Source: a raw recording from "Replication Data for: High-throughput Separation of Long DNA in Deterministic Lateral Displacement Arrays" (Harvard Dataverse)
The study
The authors drive purified, dye-stained DNA by pressure through arrays of micropillars designed to sort by size (deterministic lateral displacement), and test how DNA length, concentration, flow speed and array design affect its sideways position. No cells or enzymes; transport is passive.

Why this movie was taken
It is one of a set filmed at array inlet and outlet at several pressures, to compare where DNA enters and leaves. The sample mixes phage T4 DNA (166 kbp, 8 µg/mL) and phage lambda DNA (48.5 kbp, 24 µg/mL) in about 1x TE with Pluronic. Only YOYO-1-stained T4 DNA is shown (grey, FITC filter); lambda was filmed separately. Pillars are unstained (pitch about 18 µm, gaps 2.8 µm). This is the inlet: sample is fed along one side, next to DNA-free buffer; flow is inferred to run bottom to top. Pressure 1000 mbar, mean gap speed about 8.6 mm/s (inferred). Widefield 10x, 1.6 µm/pixel; 148 frames, 101.7 ms apart, about 15 s, exposure 100 ms. Flow start time is unknown. Moving DNA is motion-blurred, individual molecules in the stream cannot be followed, and apparent pattern motion may be aliased. Fixed contrast, gamma 0.7, light smoothing.

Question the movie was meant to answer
How is the T4 DNA distributed across the array width at the inlet at this pressure, and does that distribution change over time?

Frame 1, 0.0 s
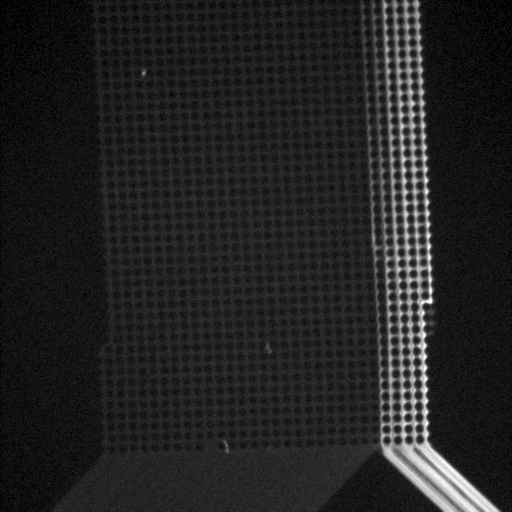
T4 DNA is a 166 kbp polymer that coils in solution and can stretch and deform in flow. Here pressure alone carries it into a pillar array beside DNA-free buffer; lambda DNA, stained with a different dye that this filter does not pass, travels with it unseen. In deterministic lateral displacement generally, objects below a critical size follow the fluid and periodically step between pillar columns, whereas larger ones are bumped along the tilted columns. The experiment asks which path these soft, possibly interacting coils take at about 8.6 mm/s in the gaps, and whether it is steady.

The YOYO-1 signal shows DNA already filling the inlet and array, so flow is established. It enters as a narrow band spanning roughly five gap lanes beside the sample-side wall, while the wide buffer region carries almost none. DNA is already uneven in the feed channel, forming streaks along the flow. Inside, most follows the slanted lanes, but the buffer-side lanes dim downstream and DNA fills a new lane where the wall steps outward. This suggests some coils cross columns toward the wall, as fluid-following molecules would, though one frame cannot separate this from uneven supply. Isolated bright specks among the buffer-side pillars are probably trapped DNA or aggregates; later frames can test whether they stay put.

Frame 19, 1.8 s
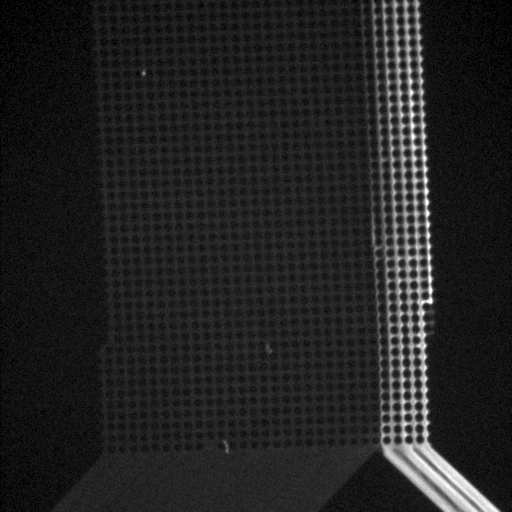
The T4 DNA stream keeps its overall path while its concentration profile fluctuates inside. At the inferred speed, DNA should cross this view in a fraction of a second, so the fluid has probably been replaced several times since 0.0 s. The band still hugs the sample-side wall across the same few lanes, with no net spread into the buffer, so the array and inlet streams set its boundaries rather than one pulse of sample.

Within the band, DNA shifts among lanes from moment to moment: by 1.8 s it is denser in the lane just inside the wall lane downstream, and the feed channel's streaks have changed in strength. Uneven supply probably contributes, perhaps through interacting, concentrated coils. The outermost buffer-side lane still fades downstream, making a passing supply fluctuation a less likely cause and keeping crossing toward the wall plausible.

The isolated bright specks have not moved despite the flow, supporting trapped DNA or aggregates.

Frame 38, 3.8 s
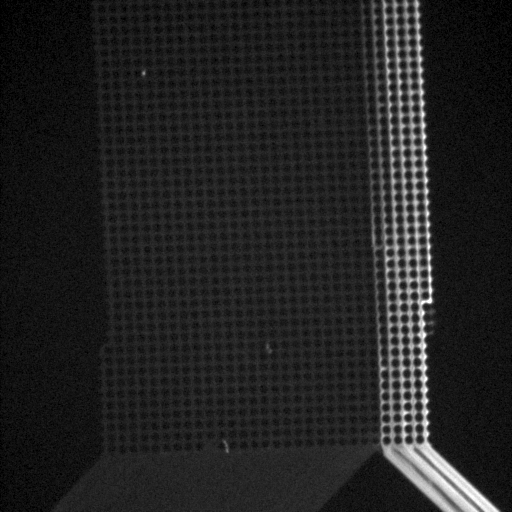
The outermost buffer-side lane of the T4 DNA stream runs low and then refills, while the stream as a whole holds its position beside the sample-side wall. From 1.8 to 2.3 s DNA in that lane thins to about a third of its usual level at the far end; by 2.6 s it is back. The dense stretch just inside the wall lane at 1.8 s has gone, so it too was a passing fluctuation. DNA in the second lane from the buffer edge weakens, recovers and is weaker again downstream at 3.8 s, so the band's buffer-side edge flickers rather than steadily retreating.

DNA in the feed still arrives as parallel streaks of changing strength. Patchy supply is unlikely to be the whole cause, though: lane contents vary by about 4 to 12% near the array entrance but by about 11 to 30% at the far end, so the unevenness grows as DNA passes the pillars. Coils crowding, snagging or stepping between lanes could do this; these frames do not say which.

I should qualify the earlier reading of the outermost lane: its signal is not a simple downstream fade, because it strengthens locally beside a persistent cross-link to its neighbour, then fades. A fixed defect or trapped DNA there may divert some coils outward, so fading alone is weaker evidence for size-dependent crossing.

The isolated specks remain lodged.

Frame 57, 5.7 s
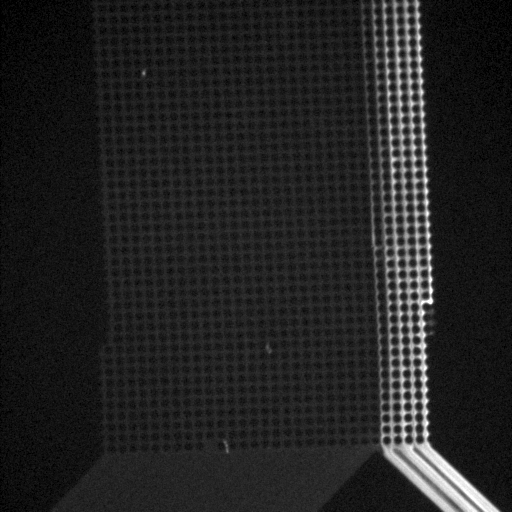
The T4 DNA stream keeps its width and place beside the sample-side wall, while its buffer-side edge brightens again. DNA in the second lane from the buffer edge, weak downstream at 3.8 s, recovers within a fraction of a second and is still clearly visible at 5.7 s. That supports a reversible fluctuation in how much DNA the lane receives over a net shift, although the feed still brings DNA in uneven streaks whose changes cannot be matched lane for lane.

Inside the band, DNA brightens briefly at single spots between pillars, including one in the third lane at 5.7 s. Freely carried coils should pass many pillar rows during one exposure, so a spot this compact suggests DNA that lingered, perhaps in slow fluid between rows, briefly snagged or accumulating through coil interactions.

The cross-link to the outermost lane persists, with the lane again strongest just downstream, strengthening the case for a fixed local diversion. The isolated specks stay lodged.

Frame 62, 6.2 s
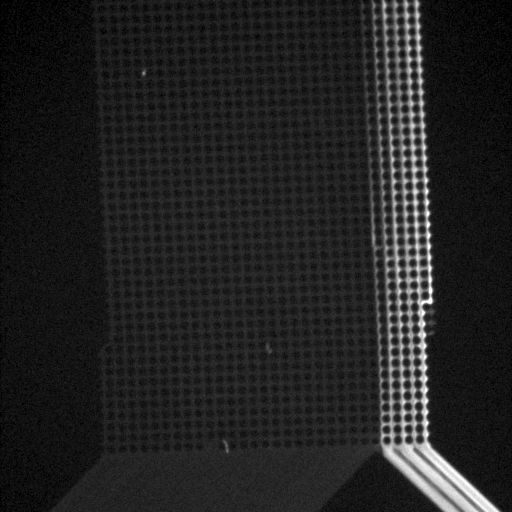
The T4 DNA stream remains in the same lanes beside the sample-side wall while its internal pattern rearranges faster than it can be followed from one exposure to the next. The compact bright spot in the third lane at 5.7 s is gone by 5.8 s. DNA there therefore lingered only briefly, which argues against a lasting trap and fits a passing dense patch or a short snag. Other brightening between pillars, in the lanes nearer the wall around 6.0 s, fades just as quickly, and by 6.2 s DNA is spread more evenly among the inner lanes.

DNA in the feed channel still arrives in streaks of changing contrast, but the lanes have so far varied more at their far end than at the entrance, so uneven supply can explain only part of this and crowding or snagging among the pillars probably adds to it. The second lane from the buffer edge stays filled, with no steady retreat or spread into buffer.

The outermost lane still strengthens at the cross-link and fades downstream, and the lodged specks do not move, so these features are fixed while the inner fluctuations are transient.

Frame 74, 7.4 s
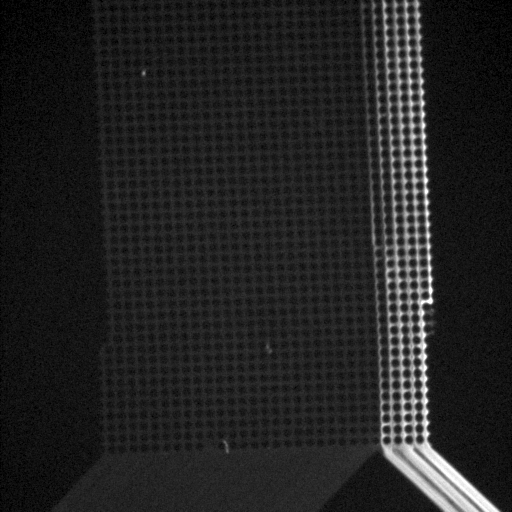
A dense run of T4 DNA passes along the second lane from the buffer edge and out of view, while the stream as a whole keeps its path beside the sample-side wall. At 6.3 s that lane is dense through the middle of the array, and at 6.4 to 6.5 s its far end is about 75% brighter than usual, the largest rise there so far. The outermost lane is weak at its far end at 6.4 s, but without a mirrored change over the following frames exchange between the two lanes is only one possibility.

Around 6.6 s DNA is concentrated just downstream of the cross-link in the outermost lane while the second lane there has weakened. By 6.8 s the outermost lane is visible to the end of the view, and it stays traceable that far at 7.4 s. The fixed site therefore seems to divert a varying amount of DNA.

A few rows past the cross-link, the outermost lane also holds about half as much DNA signal again as in the first seconds, although the same lane farther downstream has risen far less. DNA is probably collecting at that spot instead of only flowing past.

DNA elsewhere in the band still redistributes briefly, without progressive spread into buffer, and the lodged specks hold.

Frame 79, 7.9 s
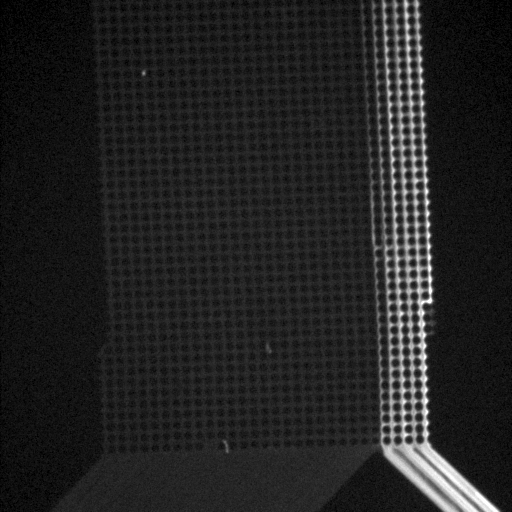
The T4 DNA stream keeps its lanes beside the sample-side wall, and only the sharing of DNA among them changes. By 7.8 to 7.9 s, DNA in the third lane from the buffer edge is somewhat denser through the middle of the array, while the second lane stays comparatively weak. The feed streaks also shift in contrast, so patchy supply can explain this, with coil crowding a possible addition. The change is close to the usual flicker and brings no spread into the buffer.

DNA in the outermost lane remains strongest just downstream of the cross-link, then weakens, as expected if a fixed site keeps diverting a variable amount.

The lodged objects still hold position. Two of them, at the array entrance and farther in, are short threads roughly one pillar pitch long, drawn out broadly along the flow. That fits snagged, partly stretched DNA or a small bundle, although stained fibre debris could look the same.

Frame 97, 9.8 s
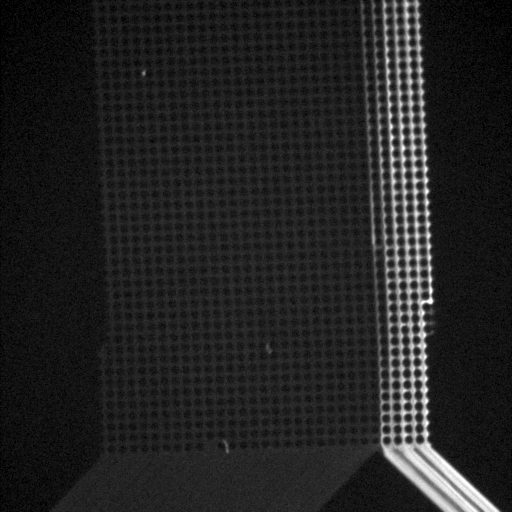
Dense T4 DNA appears in four neighbouring lanes at once near the end of this interval, while the stream keeps its place beside the sample-side wall. The third lane from the buffer edge and the one wallward of it brighten from 9.4 s, and by 9.8 s the outermost, second, third and fourth lanes all carry a dense stretch at about the same distance along the array. A rise shared by several lanes suggests a common cause, such as a denser stretch of sample or a brief change in flow, more than swapping between two lanes. Lanes otherwise fluctuate largely independently, so one coincidence is weak evidence.

DNA in the outermost lane is traceable to the end of the view at 8.9 s, dims there around 9.3 and 9.7 s with a brief recovery between, and is clear again at 9.8 s. The second lane shows no matching loss, which weakens the 7.4 s hint of exchange.

The link itself is faint at 9.8 s although the lane beyond it is well filled, so signal lingering there probably does not measure how much DNA passes. The spot a few rows past it now holds roughly twice its signal of the first seconds, so DNA has probably lodged there.

Nearer the wall, dense patches around 8.2 s are gone by 8.5 s, again too brief for lasting traps. DNA shows no progressive spread into buffer, and the lodged objects hold.

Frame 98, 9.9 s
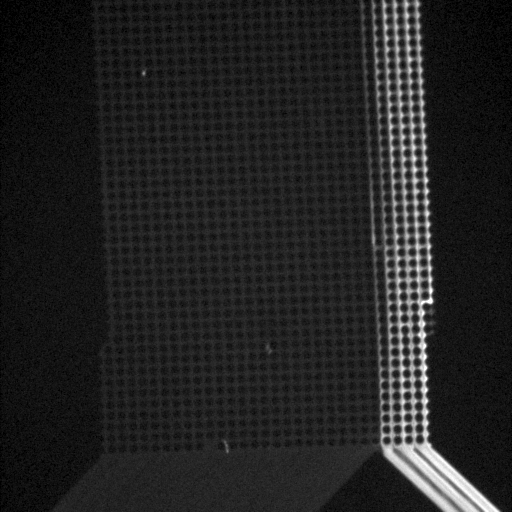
The dense T4 DNA that spanned several lanes at 9.8 s moves on downstream, while the stream stays within the same lanes beside the sample-side wall. In the second lane from the buffer edge, the dense stretch lay through the middle of the array at 9.8 s; by 9.9 s it lies about eight pillar rows farther on, near the far end, and the lane behind it has thinned. The third and fourth lanes change in the same way, dense only near their far ends at 9.9 s. DNA therefore seems to have been carried along its own lanes at roughly 1.5 to 2 mm/s.

The outermost lane dims at the same time, mostly through its middle. Coils moving inward from it could also brighten the second lane, but the patch already present upstream makes this exchange unnecessary.

DNA in the outermost lane is still strongest just downstream of the cross-link. No DNA spreads farther into the buffer, and the lodged objects hold.

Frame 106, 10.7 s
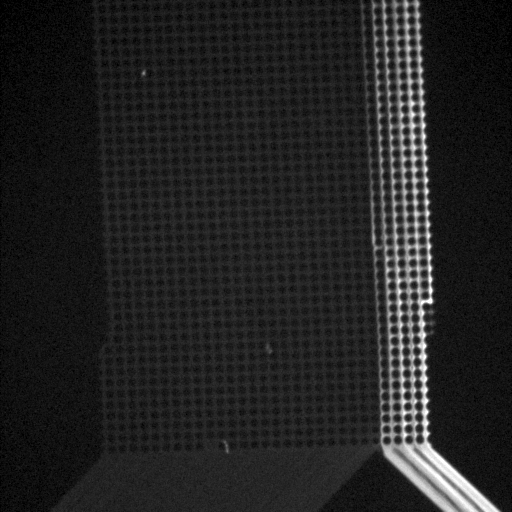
The T4 DNA stream still keeps to the same lanes beside the sample-side wall, and again only the sharing of DNA among them changes. A compact patch brightens between pillars in the third lane from the buffer edge at 10.2 s. By 10.3 s that lane instead carries a longer dense streak, mostly downstream of the patch's position, and by 10.4 s it is close to its neighbours again. Coils probably snagged or crowded briefly and were then swept on, since a freely carried clump is smeared into a streak during one exposure while a held one stays compact. A separate clump arriving in the same lane could look similar.

DNA in the second lane rises at the array entrance from 10.3 s, about a quarter above its usual level by 10.5 s, and its far end strengthens by 10.7 s. Here a denser supply is a sufficient cause. Over the same time the outermost lane weakens past the cross-link and recovers by 10.7 s, and DNA becomes denser in the lane just inside the wall lane. The cross-link and lodged objects persist, and no DNA spreads into the buffer.

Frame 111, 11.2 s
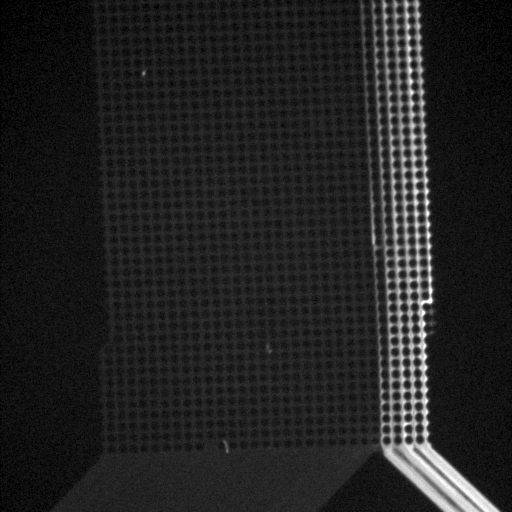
The T4 DNA stream still follows the same lanes beside the sample-side wall, while its outermost lane goes through another rise. DNA there fades downstream through 11.0 s, then by 11.2 s it is brighter just past the cross-link and traceable to the end of the view. The cross-link itself is fainter at that moment, supporting the 9.8 s view that signal lingering in the link does not measure how much DNA passes it.

Near the wall, the dense stretch just inside the wall lane evens out by 10.9 s, then returns by 11.1 s and lies farther along at 11.2 s. That lane therefore seems to receive repeated dense patches, although apparent travel between exposures may be aliased. In other work, lambda DNA at 400 µg/mL, about four times its overlap concentration, forms elastic waves in pillar arrays (PMC10893274). This mixture holds only 32 µg/mL in all, so such waves are not expected from that comparison, although longer T4 coils overlap sooner and elastic effects remain untested here.

No DNA spreads into the buffer, and the lodged objects hold.

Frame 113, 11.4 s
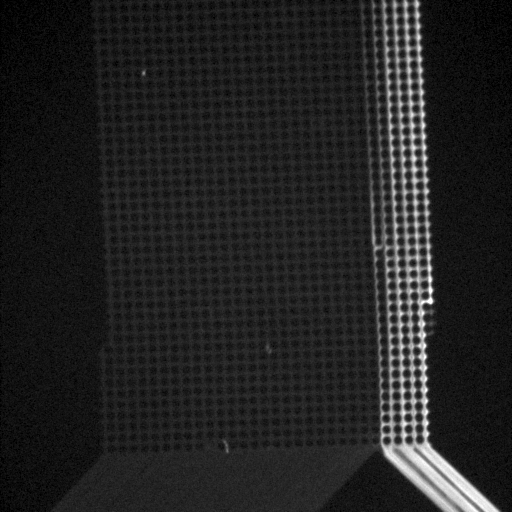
T4 DNA at the fixed cross-link switches from passing through to lingering, while the stream as a whole keeps its lanes. At 11.2 s the link holds little signal and the outermost lane beyond it is bright. That lane dims by 11.3 s, and at 11.4 s DNA fills the link again while the lane's far end is fainter. Together with 9.8 s, this inverse pattern suggests that DNA may collect at the link and then be released along the lane, though there are too few cycles to show it. The second lane also looks weaker beside and just beyond the filled link, as expected if coils are diverted outward there, but patchy supply could do the same.

Nearer the wall, the dense stretch just inside the wall lane has dispersed by 11.3 s. A small patch at the array entrance persists from 11.2 to 11.3 s and is gone by 11.4 s, so some DNA probably snags briefly there too. No DNA spreads into the buffer, and the lodged objects hold.

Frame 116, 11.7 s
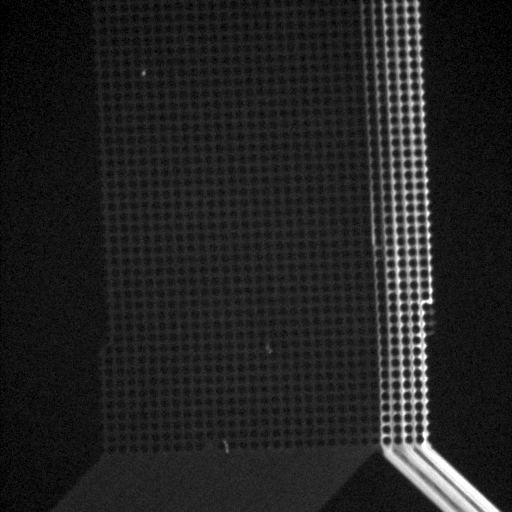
T4 DNA thins in the cross-link while a denser stretch moves down the outermost lane, and the stream as a whole keeps its lanes. The link, filled at 11.4 s, fades stepwise to 11.7 s. The outermost lane just past it is well filled at 11.5 s, the middle of that lane is brightest at 11.6 s, and the lane is traceable to the end of the view at 11.7 s. The order fits DNA collecting at the link and then being released along the lane at roughly 1 to 2 mm/s.

One cycle does not establish it. The second lane also brightens beside that stretch at 11.5 s and weakens afterward, so a fixed site diverting a varying share of coils outward, or a denser supply to both lanes, could give the same sequence. Signal held at the fixed spot a few rows past the link also makes the start of the pulse hard to separate from DNA lodged there.

A faint bridge between the second and third lanes farther downstream appears at 11.6 s and is gone by 11.7 s, probably a brief snag or dense patch. By 11.7 s a dense patch has also entered the third lane. No DNA spreads into the buffer, and the lodged objects hold.

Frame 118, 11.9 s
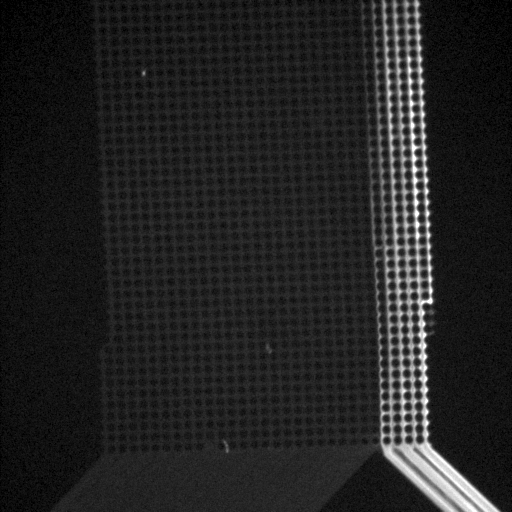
A compact, bright clump of T4 DNA apparently runs along the wall-side edge of the stream without leaving its slanted lane. At 11.8 s, DNA is dense beside the wall from the array entrance to just past the outward step. By 11.9 s the dense stretch has left those rows and occupies the next 17 or so, in the same lane, which is now one lane inside the wall. The two stretches are equally long, sharp-ended and meet end to end, as expected if something much shorter than either moved steadily while the exposure drew it into a streak. A long strand would overlap its earlier position, so an aggregate or tangled cluster of coils is more likely.

The step of about 0.3 mm in 0.1 s gives close to 3 mm/s. That agrees with fluid moving at 8.6 mm/s in the gaps but slowing in the wider spaces between rows, so the clump probably travels with the flow. Keeping to its column over this stretch fits bumping, but is too short to show it.

In the third lane from the buffer edge a weaker, more diffuse dense patch also moves downstream. At the buffer-side edge the outermost lane dims downstream, again reversibly. The lodged objects hold.

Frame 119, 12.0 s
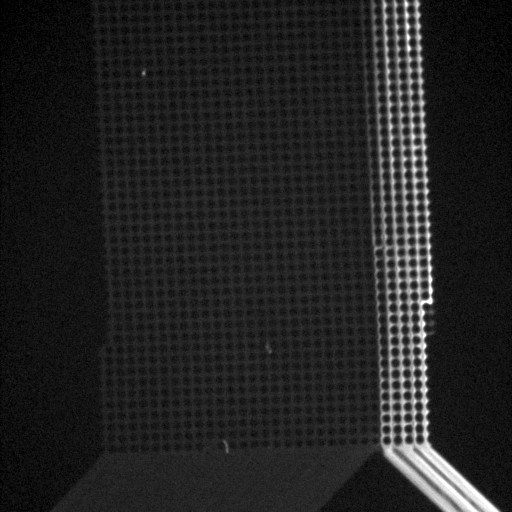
The compact clump of T4 DNA continues along its slanted lane and starts to leave the view, while the stream as a whole keeps its place. At 11.9 s its streak covered the middle of the lane just inside the wall lane. By 12.0 s those rows match their neighbours and only the far end of the lane is dense, beginning about 17 rows farther on, almost where the earlier streak ended. This second equal, end-to-end step without a lane change strengthens the reading of one short object carried at about 3 mm/s, probably an aggregate or cluster of coils, and makes a chance sequence of separate strands unlikely.

The diffuse patch in the third lane from the buffer edge has also reached its far end, so denser DNA is being carried along more than one lane.

At the buffer-side edge, DNA brightens at the cross-link and between the second and third lanes beside it. The outermost lane fades toward its far end while the second lane strengthens there, so the link again holds signal without feeding the outer lane. The lodged objects hold.

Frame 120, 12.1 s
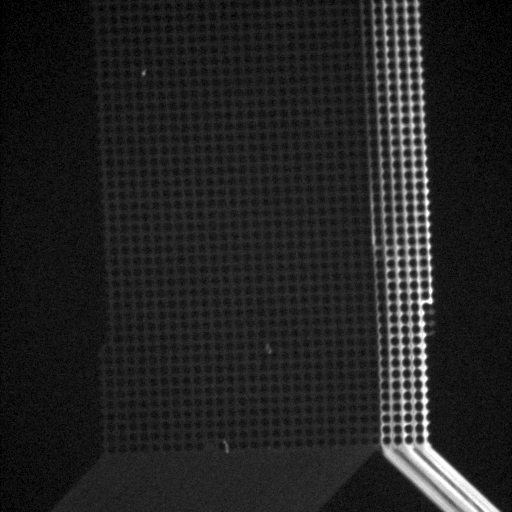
The clump of T4 DNA has left the view and denser DNA is entering behind it, while the stream as a whole keeps its lanes. The lane just inside the wall lane was dense only near its far end at 12.0 s, and by 12.1 s it matches its neighbours there, as expected for an object moving at 3 mm/s. The same lane is now modestly denser near the array entrance, where it runs beside the wall, and the wall lane is denser beyond the outward step. The feed's streaks have changed again, so fresh supply probably causes at least the first.

At the buffer-side edge, the cross-link and the bridge beside it fade together as the outermost lane brightens just past the link. This is another case of a fainter link with a filled lane, as at 11.2 s. The second lane remains visible to the far end, so matching exchange is not evident. No DNA spreads farther into the buffer, and the lodged objects hold.

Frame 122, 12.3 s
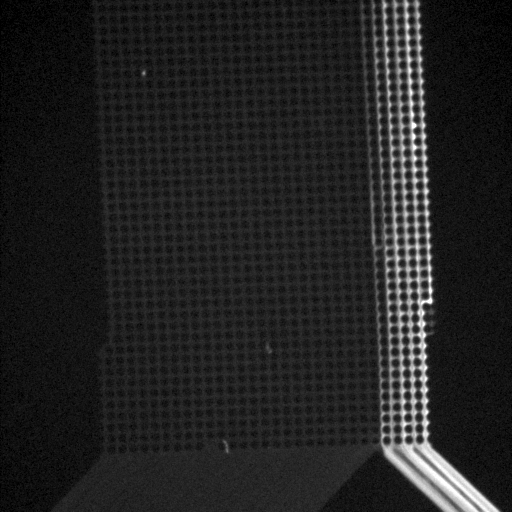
A second patch of dense T4 DNA runs down the lane just inside the wall lane, somewhat slower than the first. It was near the array entrance at 12.1 s. At 12.2 s a dense stretch covers about 12 pillar rows in the middle of that lane, and by 12.3 s the next 13 or so rows toward the far end are dense instead. The stretches again meet end to end, as expected for a short patch smeared by its own motion, now at roughly 2 mm/s.

The signal at 12.3 s is uneven, with compact bright spots between neighbouring pillars near the rear of the stretch. Freely carried DNA should be drawn out along the lane, so some molecules probably lingered there, caught on pillars or crowded together, which could also explain the lower speed. Fresh DNA joining the patch could look the same.

At the buffer-side edge, the outermost lane dims just past the link by 12.3 s yet is still traceable to the far end, so it does not follow the link's brightness in any strict way. No DNA spreads into the buffer, and the lodged objects hold.

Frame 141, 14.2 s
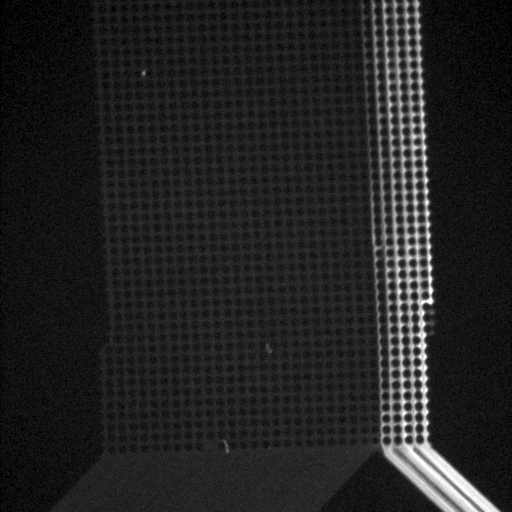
The T4 DNA stream keeps its lanes beside the sample-side wall, and its internal crowding again proves short-lived. The compact spots in the lane just inside the wall lane at 12.3 s are gone by 12.6 s, so any molecules caught there were soon released or swept on. DNA is then denser farther inside the stream, concentrates again in the lane just inside the wall lane around 13.2 to 13.6 s, and is more even by 14.2 s. The dense sites recur in the same lanes but not at one fixed pillar, which fits strands arriving from an uneven feed, or crowded coils catching briefly, better than a lasting trap.

At the buffer-side edge, the outermost lane is weak at 12.6 s and stronger past the cross-link by 13.2 s. At 14.2 s DNA fills the link while that lane remains visible beyond it, again showing that the two are not strictly opposed.

After 14 s, DNA shows no lasting spread into the buffer and the lodged objects hold: the band is steady in position, unsteady in content.

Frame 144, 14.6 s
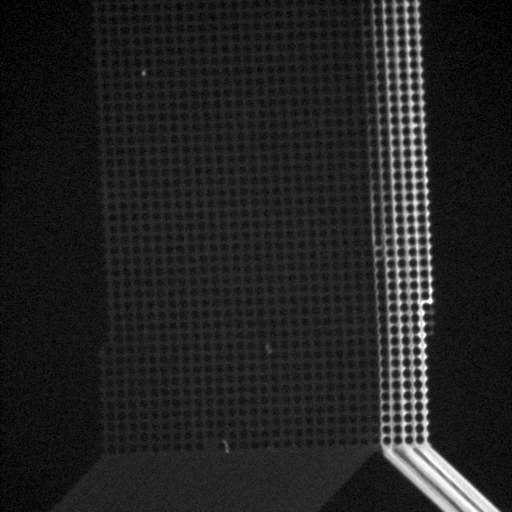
T4 DNA keeps to the same lanes beside the sample-side wall, while the densest material moves from one lane to another within about 0.3 s. By 14.5 s DNA forms a long dense streak in the third lane from the buffer edge. By 14.6 s that streak has evened out, and DNA is instead patchily concentrated in the lane just inside the wall lane. No sideways passage between them is visible, so separate strands from the uneven feed are likelier than one strand crossing columns, with brief crowding or snagging possibly adding the patches.

At the buffer-side edge, DNA at the cross-link thins at 14.3 s and refills by 14.6 s, when the outermost lane fades toward its far end, another reversible swing.

Near the end of the recording, the inlet distribution is still a narrow wall-side band with fixed limits and fluctuating lane-to-lane content. The lodged objects have held throughout, but whether feed patchiness or coil interactions dominate remains unresolved.

